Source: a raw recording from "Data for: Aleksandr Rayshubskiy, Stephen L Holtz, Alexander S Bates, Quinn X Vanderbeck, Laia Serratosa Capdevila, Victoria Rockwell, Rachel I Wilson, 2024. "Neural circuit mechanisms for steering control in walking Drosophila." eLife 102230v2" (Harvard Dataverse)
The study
The deposit holds 177 volumetric two-photon trials of the central complex from four experimental and four control flies. From file labels, E-PG compass neurons (60D05) carry GCaMP6f, and pump puffs, presumably ATP, are meant to activate P-EN1 neurons through the channel P2X2.

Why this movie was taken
It is one control recording of many, control fly 02, trial 2, inferred to have the P2X2 transgene but no P-EN1 driver. The fly is inferred to be tethered on a ball. Top: green is channel 1 (inferred GCaMP6f), magenta the red detector (source unknown). Bottom: green dF/F, black-red-yellow-white, 0 to 1.6, relative to each pixel's 20th percentile. 250 frames, 0.2421 s apart, 0 to 60.5 s. Inferred puffs at 3.5, 16.4, 25.3, 34.4, 42.9, 50.5 and 57.1 s; substance, dose and site unrecorded. Each frame averages 3 volumes of 16 planes (nominal step 6 µm), so depths overlap. Smoothed, no motion correction: brain movement can alter dF/F. The neuropil is not named and may leave the field; scale and orientation unknown; walking not shown. Nobody chose it for an event; it may be uneventful.

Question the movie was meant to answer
Without a P-EN1 driver, does the green signal change over time, where, and does any change relate to the puffs?

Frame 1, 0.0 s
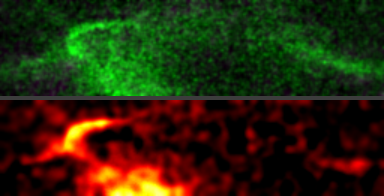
E-PG compass neurons, the cells inferred to carry GCaMP6f here, hold the fly's sense of heading. In other work, each E-PG arborizes in a wedge of the ellipsoid body and sends an axon to the protocerebral bridge; mutual excitation and broad inhibition keep one bump of activity on the ring, with matching peaks in the bridge. P-EN1 neurons carry turning signals from bridge to ring and shift that bump [PMC5440168, PMC12321575]. With P2X2 expressed in P-EN1s, ATP would open the channel, depolarize them and drive the E-PGs. This fly apparently lacks the P-EN1 driver, so the puffs test what happens without that drive: spontaneous compass activity, responses to ATP or pressure, or brain movement.

Before the first puff, calcium already appears unevenly distributed. A hooked strip of neuropil and a broader patch cut off by the field edge stand well above their own low baselines, while a slender oblique process on the other side is visible in the fluorescence but only weakly raised in dF/F. That is probably ongoing E-PG activity, since heading cells fire without stimulation, but tissue shifting over those pixels could contribute. The labelled tissue arches around a dimmer centre and gives off a process at each shoulder, which favours part of an ellipsoid body, cut off by the field, over the bridge.

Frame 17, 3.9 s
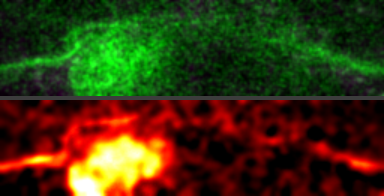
Around the inferred first puff at 3.5 s, E-PG activity probably moves from one set of labelled arbors to another. Between 3.2 and 3.9 s mean dF/F in the core of the mass more than triples, from about 0.3 to 1.1, and the thin outer process rises with it, while the hooked strip above loses about half its signal. The outlines look redrawn, but the tissue moves sideways by only about 1% of the mass's width over these frames, and each frame averages many depths, so displacement is unlikely to be the main cause. More likely, one group of arbors lights up as its neighbours dim, as a heading bump passing between wedges would produce; the fly's turning is not shown. The opposite process changes little.

The rise is already under way in the frame that contains the puff, so a P-EN1-independent response to ATP or pressure fits the timing. Chance fits too, because the signal was unsteady before any puff: core and strip were both high in the first second, at about 1.1 and 1.3, and the core had sunk to 0.3 by 2.7 s.

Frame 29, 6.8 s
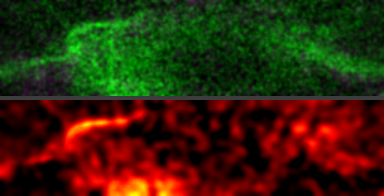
The E-PG arbors in the mass lose about half their signal between 4.1 and 4.6 s, probably because their calcium falls as a burst ends. They do not go silent: core dF/F drops from about 1.05 to 0.54, then holds near 0.5 until 5.8 s in the same place, as reduced but continuing firing would produce. The thin outer process fades more slowly, down to about a third of its peak by 5.8 s.

The second phase combines a real displacement with a change in activity. Between 5.6 and 6.3 s the whole brain shifts by about 3% of the mass's width, then drifts back, and the hooked strip reappears sharply by 6.3 s. Once that shift is allowed for, the strip still rises strongly, so its own E-PG arbors probably became active again. By 6.8 s the strongest dF/F in the mass is confined to the field edge, while the opposite process becomes broader and more diffuse. Activity has largely left the core for the strip, the edge and the far side. No puff falls in this interval, so pressure need not explain the shift; the fly's own movement might.

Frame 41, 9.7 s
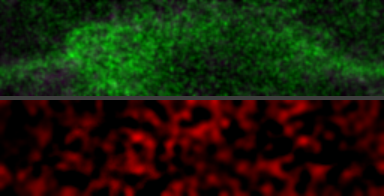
The labelled arbors settle to near their own low baselines, probably through falling E-PG calcium, a return of the tissue to its resting position, or both. The hooked strip stays strong through 7.3 s, drops abruptly by 7.8 s, then lingers weakly until 9.2 s. The patch at the field edge dims over the same step and is mostly gone by 9.2 s, and the opposite process also loses its raised dF/F. By 9.7 s only scattered, noise-like dF/F remains.

The mass and both processes keep roughly their outlines in fluorescence, so this decline needs less sideways movement than the earlier changes. Still, the strip loses its crisp edge, as a small depth shift could cause.

Low dF/F does not mean the E-PGs are silent: the mass still fluoresces more than its surroundings, which could be dense arbors or steady activity absorbed into each pixel's baseline. No puff falls here, so this quiet state is a useful reference for the next one.

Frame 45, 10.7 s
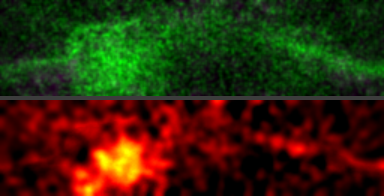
The labelled mass brightens strongly with no puff nearby, so this preparation can produce a large rise without one. That weakens any link between the 3.5 s puff and the similar brightening after it.

Two steps follow each other. By 10.4 s the mass's upper margin and the thin process joining it rise as a narrow line, which fits tissue sliding slightly across those pixels. By 10.7 s that line has faded and the core of the mass jumps to high dF/F, while its fluorescence keeps nearly the same outline. A burst of E-PG firing could load calcium into these arbors this quickly, perhaps as the heading bump moves into this region, and a core rise within a stable outline fits that better than sideways drift. However, the opposite process narrows and sharpens over the same second, so a depth shift probably contributes. Only one frame yet shows the bright core; a gradual decay in place would favour calcium.

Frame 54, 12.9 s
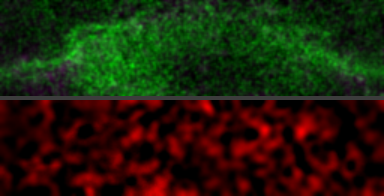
The E-PG arbors in the mass probably complete a spontaneous calcium surge that rises, holds and then ends abruptly. Core dF/F peaks at about 0.8 between 10.9 and 11.2 s, falls to a plateau near 0.5 from 11.7 to 12.4 s, and drops below 0.1 by 12.6 s. The fluorescence dims while keeping much the same outline. The plateau suggests that the arbors kept firing at a lower rate, rather than simply clearing calcium after one burst. The final loss of about four-fifths of the signal in one 0.24 s step is faster than a half-decay of roughly 0.3 s, the GCaMP6f value implied by slice work [PMC5138832], so some unseen displacement may have added to it.

Some movement is certain: the mass's thin upper margin and outer process are sharpest in dF/F around 11.4–11.7 s, when the core is already falling and the tissue lies slightly displaced. It is small, though, about 1% of the mass's width at the final drop.

The heading bump may have passed through, but no neighbouring arbor takes over the signal in view. With no puff here, neither ATP nor P-EN1 activation is needed to explain it.

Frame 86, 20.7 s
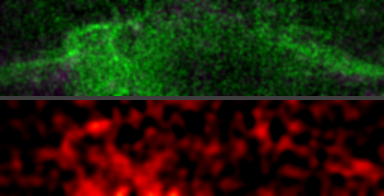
The second inferred puff, at 16.4 s, is followed by only a small, brief rise, after a larger E-PG surge that came without a puff. The core of the mass jumps to about 0.6 at 14.6 s, holds for half a second, declines through 15.6 s and is near baseline by 16.0 s, before the puff. That rise and fall within a similar outline fits a spontaneous calcium transient. About 0.9 s after the puff, at 17.3 s, core and field-edge patch rise together from about 0.2 and 0.1 to 0.5 and 0.6, and both are low again by 18.0 s. A weak P-EN1-independent response could do this, but the tissue also jerks by about 2% of the mass's width in that frame, so movement may have helped.

Activity then favours other arbors. The hooked strip is crisp at 18.0 and 19.4 s, and from 18.9 s the patch at the field edge rises to about 0.6 with a weaker rise in the core, continuing to flicker through 20.7 s. Strip and patch vary partly independently, so shared movement explains them poorly; E-PG calcium probably rose there. Coming about 3 s after the puff, this is weak evidence for a response.

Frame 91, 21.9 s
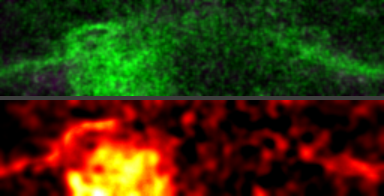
The E-PG arbors in the core of the mass probably begin another, stronger calcium transient, again without a puff: it peaks so far 5.5 s after the last and well before the next. The rise is not smooth. The core's dF/F climbs at 21.1 s, falls back at 21.4 s, partly recovers at 21.6 s, then jumps across nearly the whole core at 21.9 s, where raw fluorescence also brightens within much the same outline. Bursts of firing could do this, but so brief a fall and return also fits small depth shifts.

The curved upper rim follows a different course, strengthening through 21.4 and 21.6 s while the core is weaker. One common movement therefore explains both poorly. Some movement is still likely, since the fine line inside the mass disappears after 20.7 s, and the processes on both sides rise modestly at 21.9 s.

A third puff-free rise makes spontaneous activity, perhaps a heading bump entering these arbors, more plausible than delayed puff effects.

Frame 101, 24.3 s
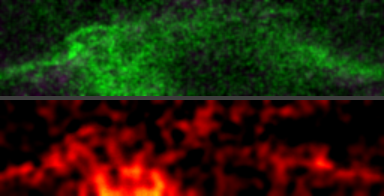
The E-PG arbors in the core reach their strongest dF/F so far, probably through intense firing, without a puff. By 22.4 s the core averages about 1.3 and much of it exceeds the 1.6 display ceiling, hiding the true peak. At the same time the outer process brightens into a line at about 0.8 to 0.9, and the opposite process rises modestly. The tissue moves by only about 1% of the mass's width, so the changed layout is mainly a change in which neurites are active: a group of E-PGs fires, lighting its arbors and, probably, the axons leaving through the outer process. The curved rim fades in dF/F over the next second but stays in place under the glow.

The signal holds above 1.2 until 23.1 s, longer than a single burst would last, so firing was probably sustained. It then falls to 0.4 by 24.3 s, retreating toward the field edge while the outer process fades with it. A shift of about 1% accompanies the end of this decline, too little to explain it alone.

The same core-and-outer-process pattern followed the 3.5 s puff. Its return about 6 s after the last puff, and before the next, makes puff pressure or ATP unnecessary; a heading bump returning to these arbors is a plausible cause.

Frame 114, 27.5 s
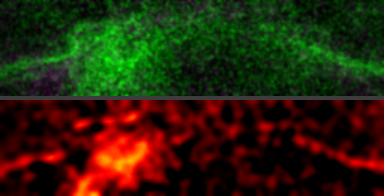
The E-PG arbors in the core brighten modestly within about half a second of the third inferred puff, at 25.3 s, probably through a small calcium transient. Before it, the patch at the field edge had been fading and core dF/F was down to about 0.2. The rise is under way in the frame containing the puff and reaches about 0.5 by 25.8 s, half the size of the one after the first puff; it weakens by 26.5 s and is low by 27.0 s. The side processes show little dF/F rise and the tissue hardly moves through the peak, which favours local calcium.

A similarly small rise followed the second puff by 0.9 s, and a large one the first. A pressure effect or a P-EN1-independent ATP response therefore deserves some weight, although the strongest surge so far had no puff near it.

The core then rises about as strongly at 27.5 s, 2.2 s after the puff. The brain shifts by nearly 2% of the mass's width in that frame, which accounts for much of the thin line above the core and the sharpened processes, but the core's own rise is far larger than such a shift gives elsewhere. That second rise is probably calcium too, and shows how easily one could fall near a puff by chance.

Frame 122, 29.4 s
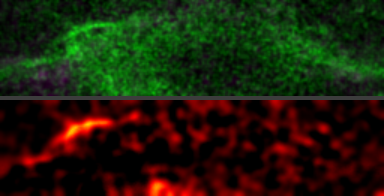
The second rise in the core peaks at 27.9 s, at about 0.8, and then fades, probably as E-PG firing stops and calcium clears. The core is still at 0.6 at 28.2 s, halves by 28.4 s, and declines more slowly to near baseline by 29.4 s. Halving in one 0.24 s frame is close to the decay implied for GCaMP6f in slice neurons, roughly 0.3 s [PMC5138832], and the tissue moves by less than 1% of the mass's width at that step, so calcium clearance can account for it.

The rim follows a different course. Broken into pieces at 28.2 s, it becomes nearly continuous with the outer process by 28.7 s, when the brain lies slightly displaced, and strengthens over the mass's shoulder at 29.4 s as the displacement eases. A bright rim over a dim core also appeared near 18.0 s. Rim and core probably report E-PG arbors that are active at different times, with small shifts altering how sharp the thin rim looks.

A small patch of arbor brightens at the field edge by 29.4 s, through local calcium or tissue entering view. No puff falls in this interval.

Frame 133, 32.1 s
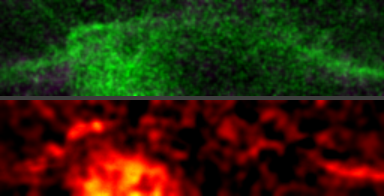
The E-PG arbors in the core first sink to a quiet state, then probably begin another calcium transient, again without a puff: the rise comes almost 7 s after the third and about 2 s before the fourth. From 29.9 to 30.6 s the core lies near or below its baseline, while the patch at the field edge, briefly extending toward the opposite side at 29.9 s, fades. Signal returns at that edge by 31.1 s and strengthens in a small spot by 31.6 s. By 32.1 s it fills the lower core, where raw fluorescence also brightens.

The rim flickers but stays nearly in place, still visible above the bright core. Unlike the 22.4 s rise, when it disappeared, this favours a local calcium increase. The signal's advance from the edge could be activity spreading through the arbors or tissue sliding into view, and the opposite process sharpens into a line at 32.1 s, so some movement probably contributes.

With the core already active, any brightening after the next puff will be hard to attribute to it.

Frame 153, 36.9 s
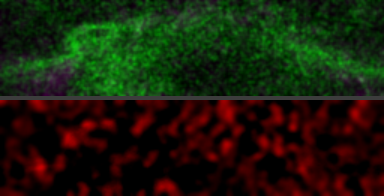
The E-PG arbors in the core probably go through several calcium surges around the fourth inferred puff, at 34.4 s. The rise in progress peaks at about 0.7 at 32.3 s and never fully subsides; a larger surge holds near 0.8 to 0.9 from 33.5 to 34.0 s, before the puff, and has fallen to 0.35 by 34.5 s. A new surge then appears at once: 0.8 at 34.7 s and 1.0 at 35.0 to 35.2 s, in both dF/F and raw fluorescence. The dip makes it distinct, and its delay, about 0.3 s, would suit a response to pressure or ATP.

Rises of very different sizes have now followed all four puffs within about a second, which strengthens the case for some P-EN1-independent effect. Yet the 33.5 s surge was almost as large and had no puff before it, so a compass already bursting repeatedly could have produced this one by chance.

At 35.2 s the outer process brightens into a line, as it did with the strong surge at 22.4 s, while the tissue shifts by only about 1% of the mass's width; neurites of the same active E-PGs explain that better than displacement. The core then fades largely in place to baseline by 36.9 s, as falling calcium would produce.

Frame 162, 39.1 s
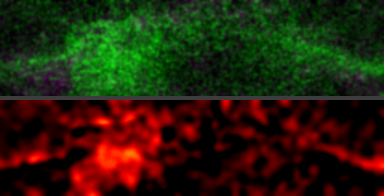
The brain shifts first, and the E-PG arbors in the core then begin another calcium rise, 4 to 5 s after the last puff and well before the next. The core stays near baseline through 37.9 s. At 38.1 s the tissue moves by about 2 to 3% of the mass's width and stays there for a second, and by 38.4 s the rim and the upper edges of both side processes light up as lines with low dF/F beneath them. Allowing for the shift removes those lines, so they are displacement rather than calcium; the core is still low.

By 38.9 s the core brightens under a rim and outer process that have barely moved, and by 39.1 s the rise fills most of the core, with raw fluorescence brighter too. The core's rise remains when the shift is allowed for, which favours local E-PG calcium, although the tissue is by then starting back. If the fly started to move or turn, one behaviour could cause both steps, but walking is not shown. Another puff-free rise makes the earlier coincidences with puffs less persuasive.

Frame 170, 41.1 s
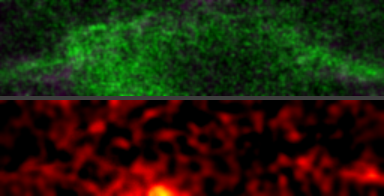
The E-PG arbors in the core probably carry a large calcium surge to its peak without a puff, in two bursts, and it then ends abruptly. Core dF/F climbs to about 0.7 by 39.4 s, dips to 0.4 at 39.6 s and reaches 1.0 at 40.1 s, with raw fluorescence brighter within much the same outline. Two bursts of firing could produce this double rise; the tissue also slides back by about 2% of the mass's width across the dip, so movement may deepen it. The outer process rises with the second burst, to about a third of the core's level.

The core is still at 0.8 at 40.3 s but at 0.25 by 40.6 s. Losing two-thirds in one 0.24 s frame is faster than the GCaMP6f half-decay of roughly 0.3 s implied by slice work [PMC5138832], yet the measurable sideways shift is under 1% and the outer process fades more slowly in place. A sharp stop in firing with fast clearance in fly arbors is possible; motion within the frame cannot be excluded.

By 41.1 s a small patch lights up at the field edge, inward of the former core. Similar edge patches appeared near 29 and 31 s; in a single frame, local E-PG activity and tissue entering view cannot be separated. The next puff, at 42.9 s, should meet a quiet core if it stays this low.

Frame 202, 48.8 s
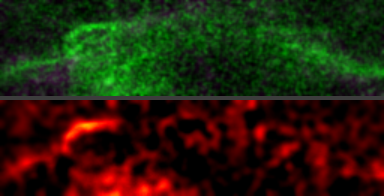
The fifth inferred puff, at 42.9 s, meets E-PG arbors whose core is quiet, and only a weak rise follows. Core dF/F is about 0.1 before it and reaches 0.3 by 43.5 s, 0.6 s after the puff, staying there for about 1.5 s. The patch at the field edge, already raised, doubles to about 0.6 over the same time and persists to 44.9 s. The clear surge comes later: at 46.4 s the core reaches about 0.7 and the lower core more, 3.5 s after the puff, and a smaller rise follows at 48.4 s. Rises after puffs have thus ranged from weak to strong, so a reliable ATP or pressure effect looks less likely.

The rim probably reports E-PG arbors with their own timing. It strengthens to about 0.7 at 44.7 s, falls by 46.2 s as the core surges, is bright again at 47.6 s over a dim core, and is raised together with the lower core at 48.8 s. The tissue stays within about 2% of the mass's width and does not settle into one position when the rim is bright, so displacement is unlikely to drive this alternation. A heading bump rocking between neighbouring arbors could, but heading is not shown.

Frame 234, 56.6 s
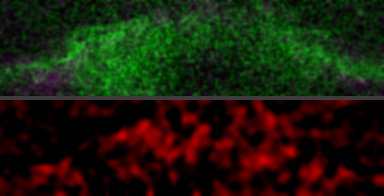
The E-PG arbors in the core are already surging when the sixth inferred puff arrives at 50.5 s, and they fall quiet straight after it, so this puff gives no sign of exciting them. Core dF/F climbs from 0.1 at 49.6 s to nearly 0.6 at 50.3 s, as the rim fades, and then drops to 0.2 by 51.0 s. The tissue moves by only 1 to 2% of the mass's width, so this is probably local calcium, with onset clearly before the puff. Responses have therefore ranged from strong to absent, which makes a consistent ATP or pressure effect still less likely.

From 52.7 to 55.6 s the core is mostly at or below its baseline and its fluorescence is dimmer, with the mass still in place. Reduced E-PG firing, perhaps with the heading bump elsewhere, fits this, but slow bleaching or a depth shift could also dim it. One brief interruption comes at 54.4 s, when core and inner arbors flicker to about 0.2 as the tissue jerks by about 2%; it is gone within about half a second and may be movement. From about 56 s a weak, patchy rise builds over the core's inner side and the arbors beyond it, before the last puff at 57.1 s; it is too slight to call a transient.

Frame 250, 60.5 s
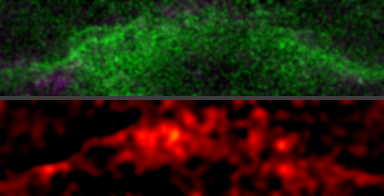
The E-PG arbors between the mass and the opposite process probably become active while the core stays quiet. The weak rise at 56.6 s now looks like the start of this change, so it began before the last inferred puff at 57.1 s. The main step comes just after it: between 57.3 and 57.8 s mean dF/F over the inner arbors doubles, from about 0.16 to 0.31, their highest level in the movie, and raw fluorescence rises there as the core falls below baseline. The labelled tissue now reads as an arch, as if activity had moved along the ring away from the mass. The tissue shifts by less than 1% of the mass's width at that step, so new calcium fits better than displacement.

The band then stays broad. A patch near the opposite process at 58.6 s lasts a single frame, so it shows no travel across and back. By 60.3 to 60.5 s the mass's inner shoulder is strongest; the tissue is then displaced a further 1 to 2%, which may add to the faint rise of the side processes.

The puff may have strengthened the band, about half a second later, but no core surge follows. Core changes after the seven puffs thus range from strong to none, while many surges occur without one: this control fly shows no consistent puff response.

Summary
In other work, E-PG neurons hold heading as a bump of activity kept by excitation and broad inhibition, and P-EN1s shift it. This control fly presumably lacks P2X2 in P-EN1s. Its arched labelled tissue is probably part of the ellipsoid body.

Its neuropil alternated between quiet and strong rises in the core of one mass. Core signal was high at the start (0.5 s), rose again as the 3.5 s puff arrived, and settled by 9.7 s. Surges followed without a nearby puff at 10.7 to 12.4, 14.6, 21.9 to 23.6, 32.3, 33.5 to 34.0, 39.4 to 40.3 and 46.4 s, and one at 50.3 s had begun before the puff it met. Others followed puffs: small at 17.3 and 25.8 s, large at 34.7 to 35.2 s; one at 27.9 s came 2.6 s after a puff. From 52.7 s the core stayed mostly quiet, and by 57.8 s inner arbors were raised instead.

These changes are mainly calcium. The tissue moved by no more than about 3% of the mass's width, the movement did not track the core, the surges survive alignment, and landmarks in the red detector did not brighten with them. Real shifts at 6.3, 10.4, 27.5 and 38.1 to 39.1 s did sharpen or create thin edge lines.

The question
Yes to change, and no consistent relation to the puffs. The green signal changes mainly in the mass's core and outer process, with different timing in the rim, field-edge patch and opposite process and, late, in the inner arbors. Core changes after puffs range from large (3.5, 34.4 s) through small (16.4, 25.3, 42.9 s) to none (50.5, 57.1 s). Their mean is no larger than expected when the puff times are slid along the recording (about one in four shifts do as well). Larger or equal surges occur with no puff nearby, and the same fly surged similarly in two trials with no puff logged. By contrast, one experimental fly with the inferred P-EN1 driver rose by more than 2 dF/F after all five of its puffs. A weak or occasional effect of pressure or ATP remains possible. Inferred puff times, seven puffs and uncorrected depth movement limit this.

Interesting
1. Core surges had no steady rhythm: intervals ran from about 1 to 7 s, and autocorrelation showed no peak at 5 to 7 s, only a weak one near 11 s. They weakened after 40 s. A heading bump returning with irregular turns could do this. Moderate confidence; test by comparing with ball rotation.

2. Two groups of arbors behave differently. The core and outer process rise and fall together, while the rim is often bright over a dim core (18.0, 29.4, 44.7, 47.6 s). The tissue lies in overlapping positions in both states, so these are probably E-PG arbors from different wedges, taking turns as the bump moves. Moderate confidence; test with single planes and assigned wedges.

3. Late activity left the core for the inner arbors (57.8 to 60.5 s), reaching their highest level in the movie. A bump could have moved along the ring, with inhibition quieting the core; its main step came about half a second after the last puff, in one trial only. Low confidence in any puff link; test against heading and repeated puffs.

